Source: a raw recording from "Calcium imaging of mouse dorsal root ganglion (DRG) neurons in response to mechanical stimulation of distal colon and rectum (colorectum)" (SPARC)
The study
The authors image mouse DRGs ex vivo, still connected to the colorectum, to characterise sensory neurons serving the gut and where they lie. VGLUT2 sensory neurons express GCaMP6f (brighter when calcium rises).

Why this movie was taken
It is one of many recordings across ganglia, mice and stimuli, not chosen for what it shows. It is a T12 ganglion of mouse 20200930 (saline group; sex and age not given). The file name indicates graded colorectal distension, 15 to 60 mmHg; onset times are not recorded. "Lyr1" is not explained. Left: widefield fluorescence, reduced in size. Right: the same field, aligned, showing each spot's rise over baseline relative to its surroundings (black none, white 5%), lightly smoothed in space and time. It hides changes shared by the whole field; focus shifts, movement or debris can light it up, and dust on the optics can give rings or crescents. The 175 frames are one in 7 of 1225, so brief events can be missed. No time stamps; complete recordings of this series last about 30 to 35 s. Scale unknown. Only a small share of a ganglion's neurons serve the colon.

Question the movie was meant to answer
Does calcium change in any neurons of this ganglion during colorectal distension, and if so, where and when?

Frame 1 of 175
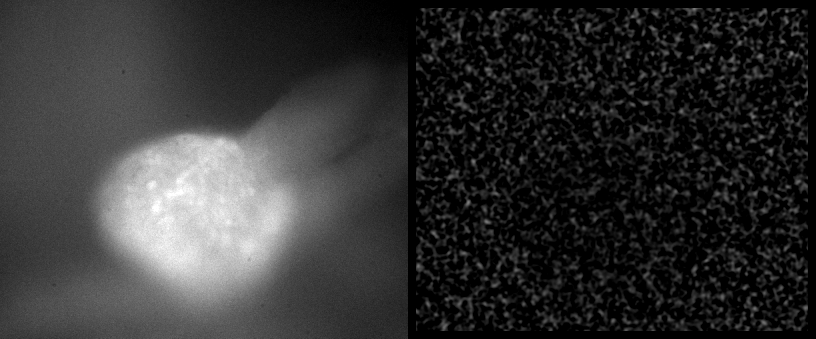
The T12 ganglion holds the cell bodies of sensory neurons whose axons run out to skin, muscle and viscera and back into the spinal cord. VGLUT2 neurons, which are glutamatergic and make up most DRG neurons, carry GCaMP6f here, so the ganglion glows as a packed rounded mass, with a dimmer nerve or root leaving one flank. A few somata near its upper surface are brighter than the rest, which may mean more indicator, higher resting calcium or simply better focus; brightness alone does not mark them as active.

Distending the colorectum should stretch afferent endings in its wall and open mechanically gated channels. Spikes would then travel along the splanchnic pathway, and as they invade the soma, voltage-gated calcium channels would admit calcium and GCaMP6f would brighten within a fraction of a second, then decay more slowly. Since few T12 neurons serve the colon, a genuine response would probably be one or a few soma-sized spots, perhaps at different pressures in low- and high-threshold afferents.

At the moment the ganglion appears to be at rest: the rise map shows only fine noise, no stronger over the ganglion than outside it, with no soma standing out. Whether distension has begun cannot be told.

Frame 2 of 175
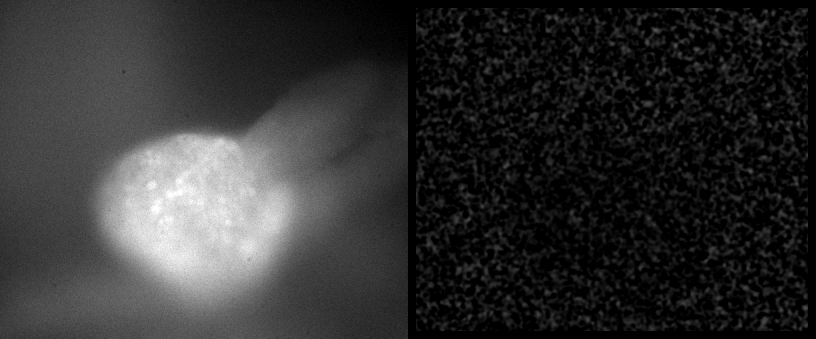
The ganglion's neurons show no calcium response over this interval, roughly a fifth of a second if the recording ran its usual 30 to 35 s. No soma rises above its neighbours in the rise map: the fine speckle is fainter than before, rearranges at random, and is no stronger over the ganglion than over the surrounding field, as detector noise would be. The same bright somata near the upper surface hold their places and relative brightness, so they are still best read as cells with more indicator, higher resting calcium or better focus.

This quiet is what one would expect if the colorectum is not yet distended, or is distended below the threshold of any colonic afferent housed here. It does not prove silence. In lumbosacral ganglia of a similar preparation even a single spike usually brightened a soma by more than 3% and took 1 to 2 s to fade (PMC6513768), so a spike in a well-focused cell should show; but somata deeper in the ganglion are blurred, and a change shared by the whole field would be hidden from the map.

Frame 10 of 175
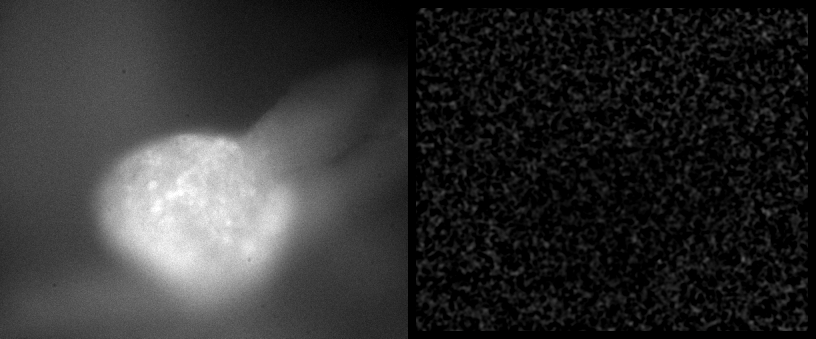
The ganglion is probably feeling the first pressure step, while its neurons stay quiet. For about a second nothing changes; then, around frame 8, the whole ganglion shifts abruptly by roughly a twentieth of a soma's width. Other distension recordings of this series, including one of an L6 ganglion on another day, also jump at this same frame, so the likeliest cause is the filling colorectum tugging on the attached tissue or otherwise disturbing the bath. The pressure itself is not recorded, so this is an inference.

No soma brightens and holds above its surroundings, and the bright upper somata keep their relative brightness. Some delay is allowed: spikes need only a fraction of a second to reach the soma, but a thin-walled gut takes time to fill and high-threshold endings need more pressure. In similar ganglia GCaMP6f takes 1 to 2 s to return to baseline after a spike (PMC6513768), so a response in a well-focused colonic afferent should span several of these sampled frames; deep cells remain untested.

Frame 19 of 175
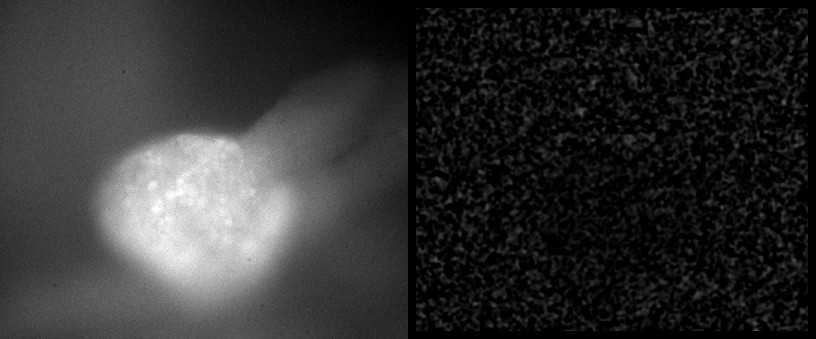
The ganglion's neurons remain without a convincing calcium response for about two seconds in which the colorectum is probably held at its first, lowest pressure. The whole ganglion keeps the slightly shifted position it took up when the step seems to have begun. No soma in the body of the ganglion rises and holds above its neighbours, so no well-focused low-threshold afferent appears to be firing.

At the ganglion's rim, near where the nerve or root leaves, a faint patch in the rise map flickers at up to about 1%. It appeared with the shift, it lies where brightness falls steeply, and it is not a clean, soma-sized spot, so displaced tissue explains it better than a weakly active neuron. If a colonic afferent were responding there, its signal should settle into a rounded cell body and follow firing, not position.

Silence at this pressure would not be surprising. Splanchnic afferents, the type a T12 ganglion houses, are mostly high-threshold mesenteric and serosal endings, and low-threshold muscular ones are rare (PMC6288476).

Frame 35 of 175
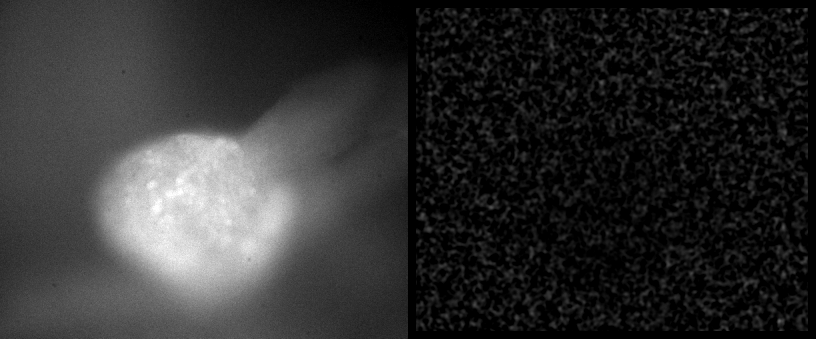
The ganglion's neurons stay at rest for about three seconds, through what is probably the end of the first pressure step. Around frame 32 the whole ganglion jumps back by about half a pixel, a twentieth of a soma's width, as it might when the colorectum is released; other distension recordings of the series jump at the same frame. No soma rises and holds above its neighbours before or after.

The faint patch at the rim near the nerve or root is still there while the ganglion is displaced, then sinks into the speckle as the tissue returns. A patch that tracks tissue position in this way is an edge artefact, not a neuron.

If the reading is right, the first step lasted about 24 sampled frames. In the comparable lumbosacral protocol each step lasted 5 s, starting at 15 mmHg (PMC6513768), and no well-focused neuron here answered it. Many T12 neurons probably serve skin, muscle or other viscera, and colonic afferents here may need higher pressure.

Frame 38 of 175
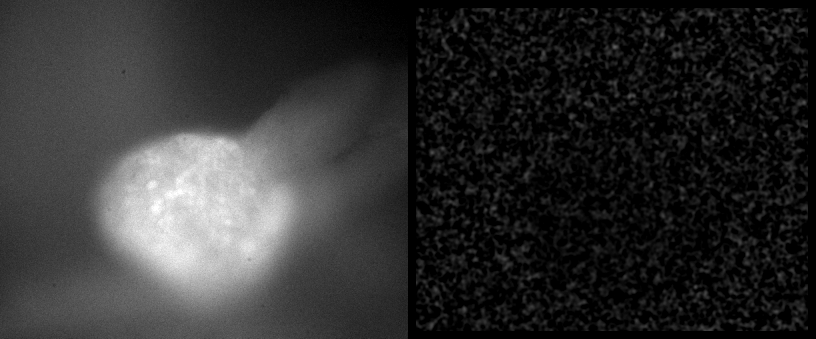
The ganglion's neurons stay quiet for about another half second, probably in a pause between pressure steps. No soma rises and holds above its neighbours: the faint specks in the rise map rearrange from one sampled frame to the next, and none stays on a cell body as a GCaMP6f transient from repeated firing probably would. The ganglion holds still in the position it returned to at the apparent release.

So short an interval adds little. It does show no late burst of firing after release, and no afterglow of calcium of the kind a strongly driven afferent would leave for a second or two.

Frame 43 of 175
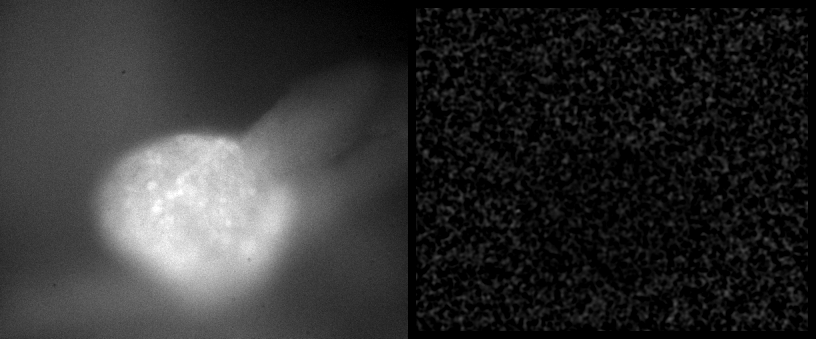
A second pressure step probably begins here, and the ganglion's neurons do not answer it at once. Around frame 40 the whole ganglion shifts again, by about the same small distance and in the same direction as at the first step, and other distension recordings of this series shift at the same frame. The faint patch at the rim near the nerve or root starts to come back with the displacement, which again marks it as an edge artefact.

No soma rises and holds above its neighbours over this second or so. The part of the rise map that flickers most lies largely over the nerve or root and the dim field beyond the ganglion, where fewer photons make the fractional noise larger, so it gives no evidence of axonal activity.

Any well-focused colonic afferent in this ganglion therefore either needs more pressure, or more time at this pressure, or was not reached by it.

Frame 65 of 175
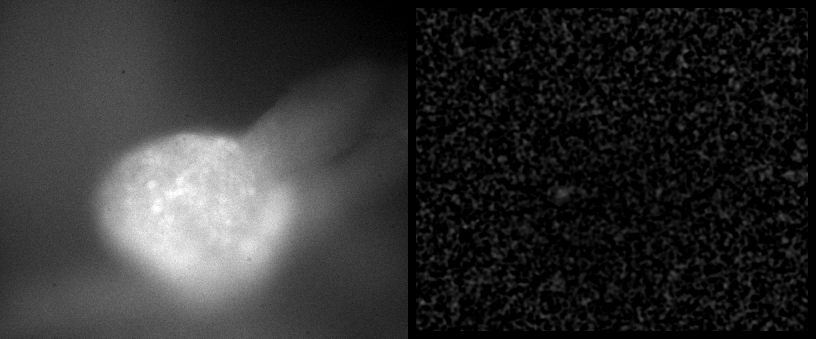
One neuron among the central bright somata now takes up calcium, the first good candidate so far. Its soma-sized spot lies on a cell body of ordinary brightness wedged between two bright ones, so the active cell is not one of the bright somata. A weak hint appears there about 1.5 s earlier and fades; then within half a second the cell rises to about 1.1% and stays up to the end, about 1.3 s so far. In similar ganglia a single spike usually gives more than 3% in a focused soma (PMC6513768), so this is probably a few spikes in a cell diluted by glow from deeper tissue, or something weaker.

Movement explains it poorly. The ganglion lies nearly still throughout the rise, its two bright neighbours show no matching change, and the rise survives when small shifts and defocus are allowed for.

The rise begins about 4 s into what is probably the second pressure step. A high-threshold afferent reached late is possible, and so is spontaneous firing. At the last frame the ganglion moves back, as at a release, with the signal already up.

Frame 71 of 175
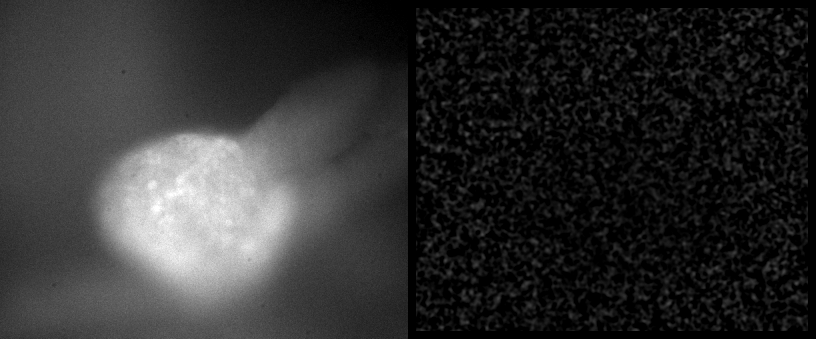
The neuron wedged between the bright somata stops building up calcium and clears it. Its spot stays in place, holds near 1% for about half a second, then falls to about a third of that by the end. With the earlier interval the episode lasted roughly 2.3 s. A short run of spikes could explain this: calcium enters the soma, then pumps and buffers clear it and GCaMP6f releases it. In similar ganglia the fall to baseline takes 1 to 2 s (PMC6513768), which fits.

The decay also argues against movement. The ganglion shifted back just before this interval, probably as pressure was released, but it then holds still while the signal fades, so position and brightness do not go together.

If this neuron is a colonic afferent, it fired late in a step and a little past its end, which is not the pattern of an ending driven tightly by stretch. Spontaneous firing fits equally well, and no other neuron joined in.

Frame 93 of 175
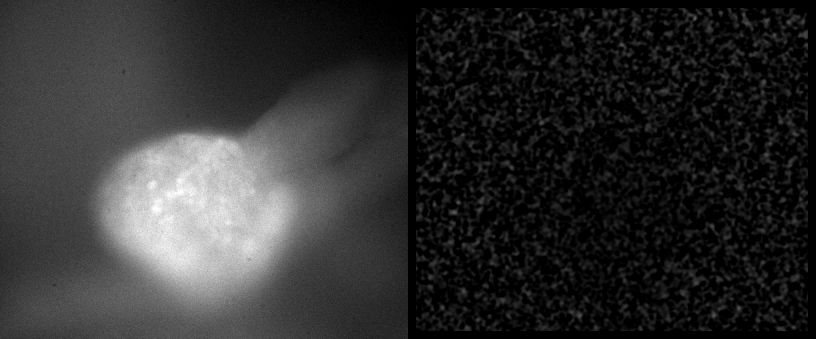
The ganglion's neurons are back at rest and stay there for about four seconds, although a third and probably stronger pressure step seems to begin just after the start. Around frame 73 the whole ganglion shifts much as at the two earlier steps. The candidate neuron wedged between the bright somata shows only the same shifting speckle as its neighbours, and no other soma rises and holds.

This is informative in two ways. The displacement alone does not light up the candidate, so its earlier rise was not simply the tissue moving. And a high-threshold afferent reached at the second step should fire again, usually more strongly, at the third; this cell does not. That counts against it being driven by stretch, although a sensitive ending can fatigue or adapt. Splanchnic mesenteric afferents, about half of the mechanosensitive colonic fibres in this pathway, often adapt rapidly (PMC6288476), so a lack of sustained firing by itself rules out little.

The earlier episode therefore stands as a probable single brief calcium rise, perhaps spontaneous.

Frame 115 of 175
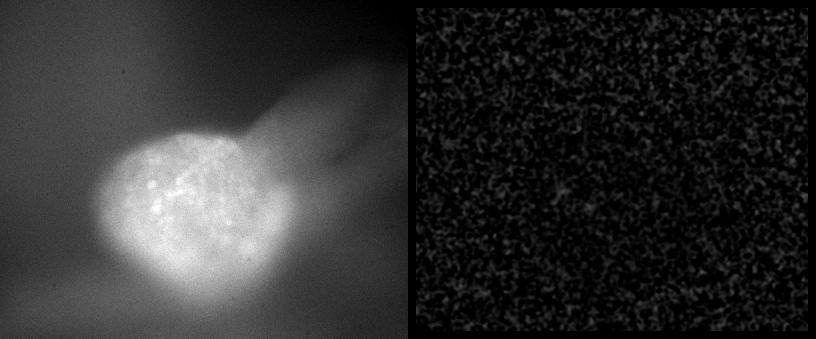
A second neuron, in the darker patch beside the central bright somata, now has a brief calcium rise. It is not the earlier candidate but lies about two cell widths from it. It climbs over about a second to nearly 0.9%, then is gone about a second later. Its start coincides with another small shift back of the ganglion, probably the release of the third step, so movement is a real rival; but the two earlier releases moved the tissue the same way without lighting this place.

A fourth step then probably begins, marked by a brief jolt near frame 106. About 1.2 s later both places start to rise, the new neuron and the earlier candidate wedged between the bright somata, each reaching about 0.7 to 0.8% by the end. The ganglion holds nearly still as they do, which favours calcium entry over displacement.

Two cells rising together early in the step expected to be the strongest could be high-threshold afferents recruited by stretch. Spontaneous firing, or activity spreading between neighbours, is also possible.

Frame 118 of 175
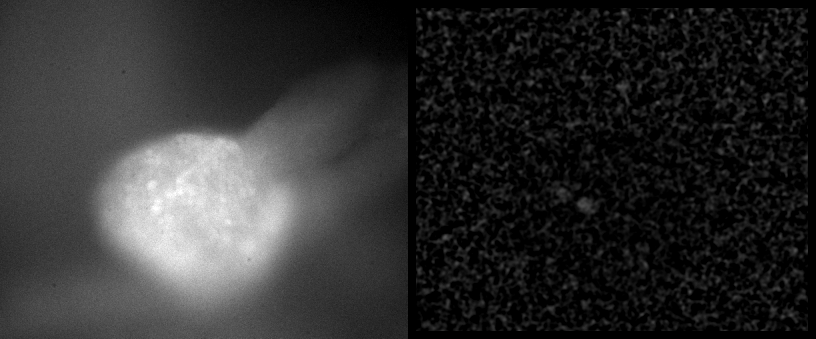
Two neurons among the central somata are now raised in calcium together, and one of them is still climbing. The cell in the darker patch, which had a brief rise a few seconds before, grows over about half a second into a rounded, soma-sized spot of about 1.2%. A build-up like this fits a run of spikes admitting calcium faster than the soma clears it, diluted by out-of-focus light from deeper cells. Its neighbour, the first candidate of the recording, is weaker but steady and slowly rising, near 0.9% at the end.

The ganglion barely moves during this rise and the bright somata around the two cells show little or no matching change, so a shift of the tissue is an unlikely cause.

This happens about 2 s into what is probably the fourth and highest pressure step, so both could be high-threshold colonic afferents recruited by the same stretch. The pressure timing is inferred, and the first candidate stayed silent during the step before, so this is a reasonable guess and no more.

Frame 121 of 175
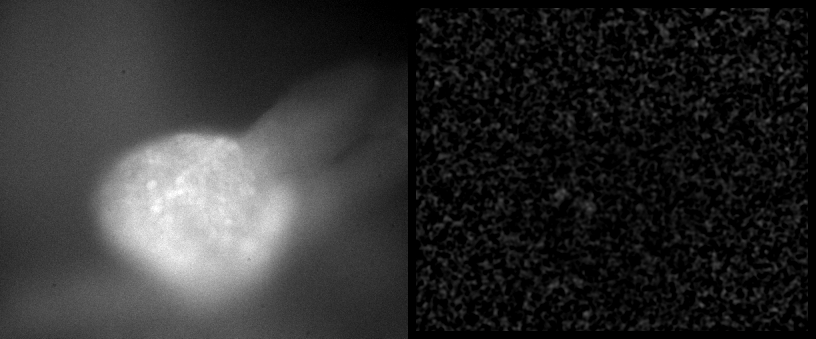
The rounded neuron in the darker patch has passed its peak and is clearing calcium, while its neighbour is just reaching its own. The first falls from about 1.1 to 0.85% over half a second; the neighbour climbs to about 1.1% and becomes the clearer of the two. Both remain well above the speckle.

Different time courses in cells only about two cell widths apart argue against one shift or refocus of the tissue lighting both, and the ganglion lies nearly still. They suit two neurons firing separately: one whose spikes are already thinning so that its pumps overtake entry, and one still being loaded.

If the fourth pressure step is still being held, as seems likely, both cells are active during it, one slowing as an adapting ending would. Whether colorectal stretch or spontaneous firing drives them cannot be told from this recording.

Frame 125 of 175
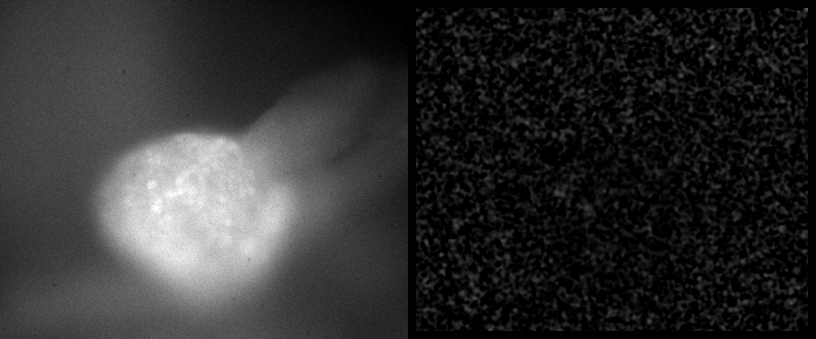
The two neurons among the central somata hold much of their raised calcium over about 0.8 s. Each eases down only gently, the neighbour wedged between the bright somata from about 0.8 to 0.7%, the rounded cell in the darker patch from about 0.8 to nearly 0.7%. Both still stand several times above the resting speckle, and no other soma joins in.

So slow a fall suggests that entry nearly balances clearance: scattered spikes keep replacing the calcium that pumps and buffers remove. A single transient in similar ganglia would be gone within 1 to 2 s (PMC6513768), whereas both cells have now been raised for nearly 3 s. That is more persistent than a rapidly adapting burst, and it would suit afferents firing at a low rate under a held stretch, as the fourth step probably still is.

The ganglion stays nearly still, so a refocus that happens to last as long is less likely than continued weak firing.

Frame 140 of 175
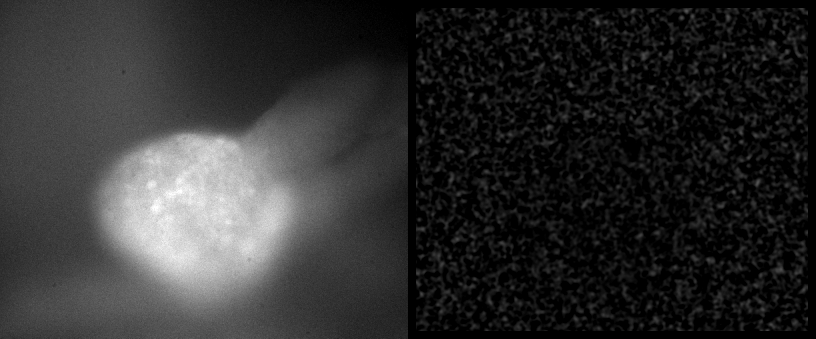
Both neurons stay raised for most of another second, and then the one wedged between the bright somata loses its calcium signal abruptly. It holds near 0.85% until about frame 130 and is down to rest within about half a second. Its neighbour in the darker patch drops at the same time to about 0.5% and keeps that faint residue to the end.

The drop coincides with a small jolt of the whole ganglion that other distension recordings of the series share, probably the release of the fourth pressure step. Two readings compete. If these are stretch-sensitive afferents, firing stopped as the wall slackened and the calcium was cleared, though faster than the 1 to 2 s usual in similar ganglia (PMC6513768). Otherwise the movement took away part of the signal. Against the second, the wedged cell was at rest in much the same position of the tissue just before this bout.

This bout lasted about 3.6 s in the wedged cell, long for one transient, and ended with the apparent release. That is the closest link to distension so far, but it rests on inferred timing.

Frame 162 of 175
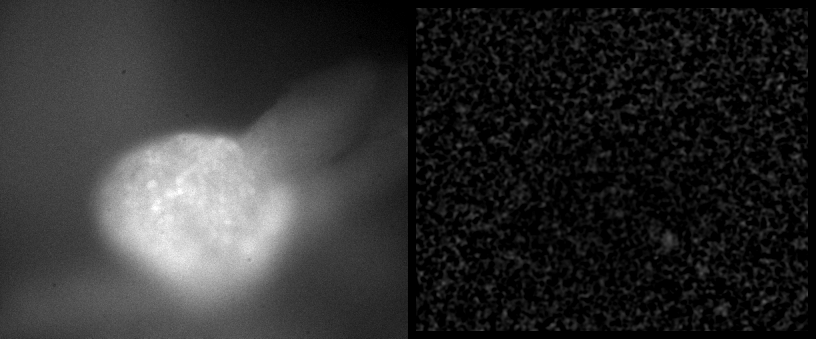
A neuron on the ganglion's flank below the nerve or root is now probably taking up calcium. The ganglion is quiet for the first two to three seconds, apart from the faint residue at the cell in the darker patch, which soon fades. From about frame 154 a soma-sized spot on the flank climbs to about 0.9% within half a second, then more slowly to about 1.1%, and holds. Growth in one place over more than a second would suit continued spiking that admits calcium faster than the soma clears it.

The central cells are at rest, so this is a new candidate. The ganglion lies still as the spot appears, and the rise remains when small shifts and defocus are allowed for, so calcium is the better explanation. No distinct cell body is resolved there, though.

Its timing does not suit a response to stretch. It begins about 5 s after what was probably the release of the last pressure step, so it is more likely spontaneous, or a slow after-effect of the distension, than a high-threshold afferent reached by rising pressure.

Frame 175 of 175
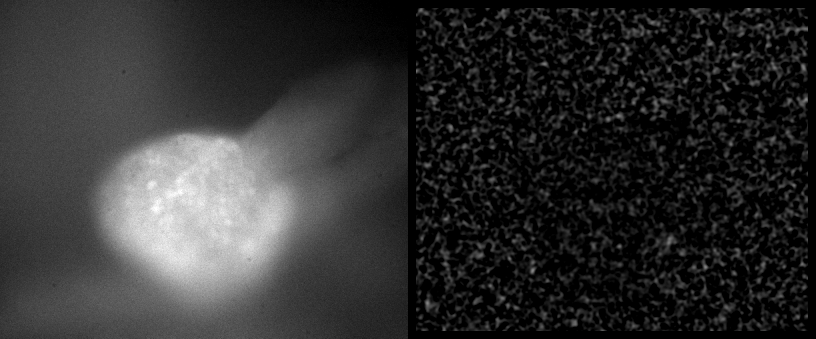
The neuron on the flank below the nerve or root holds its calcium up to the very end of the recording, making it the most persistent candidate. Its soma-sized spot stays in one place at about 1.1 to 1.4% without fading, strongest near the end. With its earlier growth it has lasted over 4 s, too long for one GCaMP6f transient, so repeated spikes probably kept replacing the calcium being cleared. The last frame is noisier everywhere, probably because smoothing has fewer frames there.

The ganglion drifts slightly over the last second and a half, but the rise began well before and does not follow the drift. A dark speck nearby, probably dust, does not explain it either: it makes only its own separate pinpoint. A slow local refocus remains possible on this uneven flank, where no distinct cell body is resolved.

No other soma joins in. Because the last pressure step had probably ended some 5 s before this cell began, ongoing spontaneous firing or a slow after-effect fits better than a slowly adapting response to stretch.

Overall, the ganglion shows no strong response, only three faint active cells, and only the central pair overlaps convincingly with a probable pressure step.

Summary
Sensory neurons in the T12 ganglion relay signals from skin, muscle and viscera. Colorectal stretch should open mechanically gated channels in afferent endings; spikes reaching the soma then admit calcium, brightening GCaMP6f. Most of the ganglion stayed at rest. The whole ganglion made small abrupt shifts, about a twentieth of a soma's width, that mark out four epochs (frames 8–31, 40–64, 73–96 and 106–129). A second recording of this ganglion shifts at the same frames, and an L6 ganglion from another day changes brightness at them in four growing steps, so these are probably the four pressure steps. If each lasted 5 s, as in the comparable protocol (PMC6513768), a frame is about 0.2 s. No soma rose convincingly in the first epoch. One neuron, wedged between two bright somata, rose by about 1.1% late in the second (frames 59–70, about 2.3 s). A second, in a darker patch beside it, rose briefly around the third release (96–105). Both rose in the fourth: the second peaked at about 1.2% at frame 118, the first at 120. The first fell to rest at the apparent release near 130; the second lingered faintly to about 143. From frame 154 a spot on the flank below the nerve or root rose to 1.1–1.4% and held to the end.

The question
Calcium probably changed in three neurons, weakly: the wedged cell (see frames 61, 66 and 120), the darker-patch cell (102 and 118) and the flank cell (154–175). Frames 35 and 85 show quiet. The rises are small, but each is soma-sized and lasts far longer than noise, and each persists when small shifts and defocus are allowed for. The tie to distension is weaker. Only the central pair's rise lies within a probable step and drops as it ends, and even there the wedged cell ignored the third step. In the sister recording, where focus differs, a spot at the wedged cell's place rose only late, well after the last step, which points to firing not locked to pressure. The flank cell began about 5 s after the last release. A strong response in any well-focused neuron is unlikely, and even single spikes should usually have shown there (more than 3% in PMC6513768); deep cells and changes shared by the whole field remain untested. Failure to respond would be unsurprising, since few T12 neurons serve the colon.

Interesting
First, the central pair lie about two cell widths apart and were raised together for over 3 s in the fourth epoch, peaking slightly apart. They might share an input, fire independently, or be linked through satellite glia, whose gap-junction coupling increases after colonic inflammation (PMC4602093); this mouse was a saline control. Confidence that calcium rose is moderate, that stretch caused it low. Repeated distensions with recorded pressure, retrograde tracing from the colon and a gap-junction blocker would test this.

Second, the flank cell held its calcium for over 4 s after distension had probably ended. It could be spontaneously active or show a slow after-effect. Confidence is low to moderate, because no cell body is clearly resolved. Longer recordings and undistended controls would help.

Third, the active central cells are not the brightest ones. That a few somata stay brighter throughout is fairly certain; whether it reflects indicator level, resting calcium or depth is not. A calcium-independent reference label, focal stacks and a final calcium-saturating ionophore could separate these.

